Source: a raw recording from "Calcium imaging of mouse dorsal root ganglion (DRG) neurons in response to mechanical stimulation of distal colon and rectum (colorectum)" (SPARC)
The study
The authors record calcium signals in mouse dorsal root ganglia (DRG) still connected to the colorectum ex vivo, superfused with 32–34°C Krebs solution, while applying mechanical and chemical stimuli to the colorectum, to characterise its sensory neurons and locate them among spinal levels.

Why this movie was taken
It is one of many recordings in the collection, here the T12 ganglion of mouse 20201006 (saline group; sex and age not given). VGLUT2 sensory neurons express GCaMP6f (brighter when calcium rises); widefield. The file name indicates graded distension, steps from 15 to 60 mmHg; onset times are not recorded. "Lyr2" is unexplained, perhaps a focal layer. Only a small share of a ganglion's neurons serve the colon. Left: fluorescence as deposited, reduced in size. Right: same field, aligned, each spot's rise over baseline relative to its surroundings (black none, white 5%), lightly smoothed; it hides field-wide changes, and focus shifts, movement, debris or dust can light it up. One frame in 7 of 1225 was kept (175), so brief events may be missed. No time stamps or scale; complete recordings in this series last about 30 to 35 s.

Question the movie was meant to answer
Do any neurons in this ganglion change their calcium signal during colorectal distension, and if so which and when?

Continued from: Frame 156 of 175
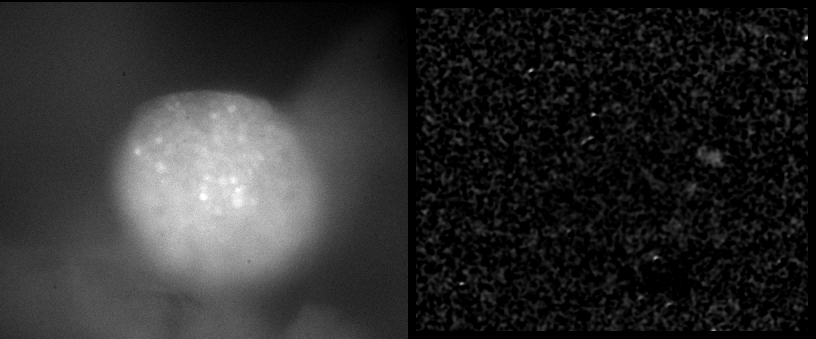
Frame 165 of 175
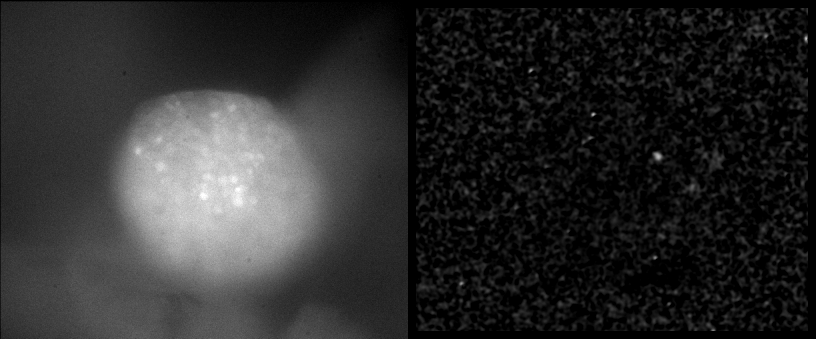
The first responder has begun firing again, just as the third recovers. Its soma, between the central cluster and the side margin, shows nothing at first, then a faint rise, then a clear compact spot, all within probably 0.8 s. The position and outline match its earlier events exactly, so this is the same cell and not a fourth one. The spot holds and ends stronger and rounder, as expected if repeated spikes keep adding calcium. The brighter central somata stay dark, which favours a local calcium rise over refocusing.

It starts probably 5 to 6 s after the ganglion last sprang back to rest, with no new displacement. If the shifts mark distension, this bout was not triggered by stretch; spontaneous firing or a contraction of the gut wall itself is likelier.

Next to the third responder, the suggested neighbour has a brief rise of its own: it peaks at about 3% early in the interval, when the third cell has already fallen, and then fades toward the grain over about 1.5 s. Such a separate time course makes it a better candidate, though slow drift could still contribute. The faint spot nearer the centre persists without clear building.

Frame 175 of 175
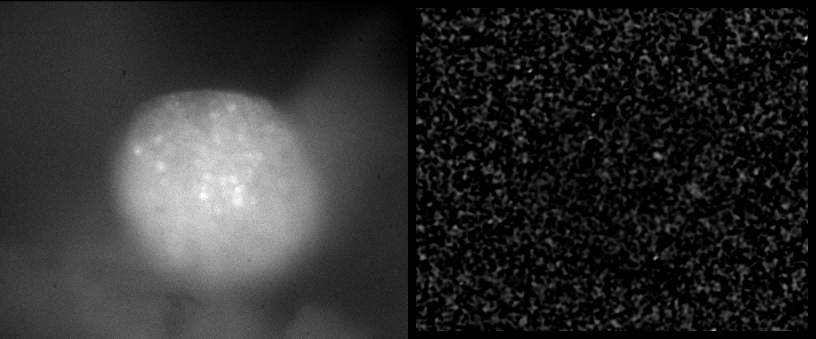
The first responder's calcium is falling again, so its firing has probably slowed, and pumps and mitochondria are clearing the load. Its soma-sized rise strengthens briefly to about 6%, as large as its first event, then weakens over probably 1.2 s to roughly half that in the last samples, where coarser grain blurs the end. The bout is therefore still unfinished after probably 3 s.

The third responder's remnant toward the margin and its neighbour's signal have sunk to near the grain. The faint spot nearer the centre persists with little change, so weak firing or focus drift remains unresolved.

Over the recording one neuron fired in repeated bouts, at its clearest at the beginning and end, a second gave one long strong response with a small afterthought, and a third near the margin responded slowly and less certainly. They overlap partly but keep separate time courses. The ganglion's four abrupt shifts, probably the distension steps, find some of these cells active and some silent, and this last bout comes well after them. That pattern suits spontaneous firing, or drive from the gut's own contractions, better than simple stretch responses, although it cannot exclude afferents that respond irregularly.

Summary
The ganglion's sensory neurons send axons to peripheral tissues. In a few these probably reach the colorectum, where stretch can trigger spikes that invade the soma, open calcium channels and brighten GCaMP6f. Times assume a 30 to 35 s recording.

Neuron A, between the central cluster and side margin, flickered weakly at first, then fired in bouts: frames 23 to 40, 65 to 81, 86 to 111, 115 to 124, and 159 to the end. Positions coincide, so the "second neuron" and late responder of my earlier count are A. Neuron B, beside the cluster, rose at frame 59, reached about 9.5% near frame 87 (the map's ceiling hid this) and declined until about 124, 11 to 13 s in all, with a small rebound at 134 to 139. A weaker candidate, C, rose toward the side margin from about 88, peaked at 150 and faded by about 160; a neighbour flared at 150 to 166.

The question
Partly answered. Neurons do change their calcium: A and B convincingly, C probably. Their rises are compact and stay put on the tissue, while the brighter somata vary by only about 1%.

Pressure was not recorded, but the ganglion shifts abruptly four times against fixed dust, at frames 9 to 31, 40 to 64, 73 to 97 and 105 to 129, each farther than the last. The same shifts occur at the same frames in two other recordings of this ganglion, and an earlier study with a similar preparation used four 5 s pressure steps [PMC6513768]. They are therefore probably the 15 to 60 mmHg steps. Against them, no neuron here responds step by step. A starts mid-step, at a release and well after the last step, and is silent through most of the second. B begins late in the second step, stays up across the release, and fades during the strongest. Distension drive is thus not supported, though delayed or irregular responses cannot be excluded, and one frame in seven may miss brief ones.

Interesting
1. A fires in bouts regardless of the inferred pressure. It may be spontaneously active, driven by gut contractions, or serve another organ. Fairly confident that it does not follow the steps, not of the cause; record without distension, then with the nerve cut.

2. A's second bout began about 1 s after B's onset, close to the second release. They may share an input, or B may excite A, as cross-talk between DRG neurons is known [PMC4602093]; but A also fires while B is silent. Low confidence; stimulate B alone.

3. A's first event cleared in about 1 s, but B's decline took 6 to 7 s, longer than GCaMP6f's usual 1 to 2 s in DRG somata [PMC6513768]. B's spikes probably thinned out, or it buffers calcium differently. The difference is fairly certain, its cause is not; record spikes and calcium together.

4. The brightest resting somata never visibly responded. They may serve other tissues, express more GCaMP6f, or be injured. Their silence is moderately certain; trace colonic neurons, then test excitability by nerve stimulation.

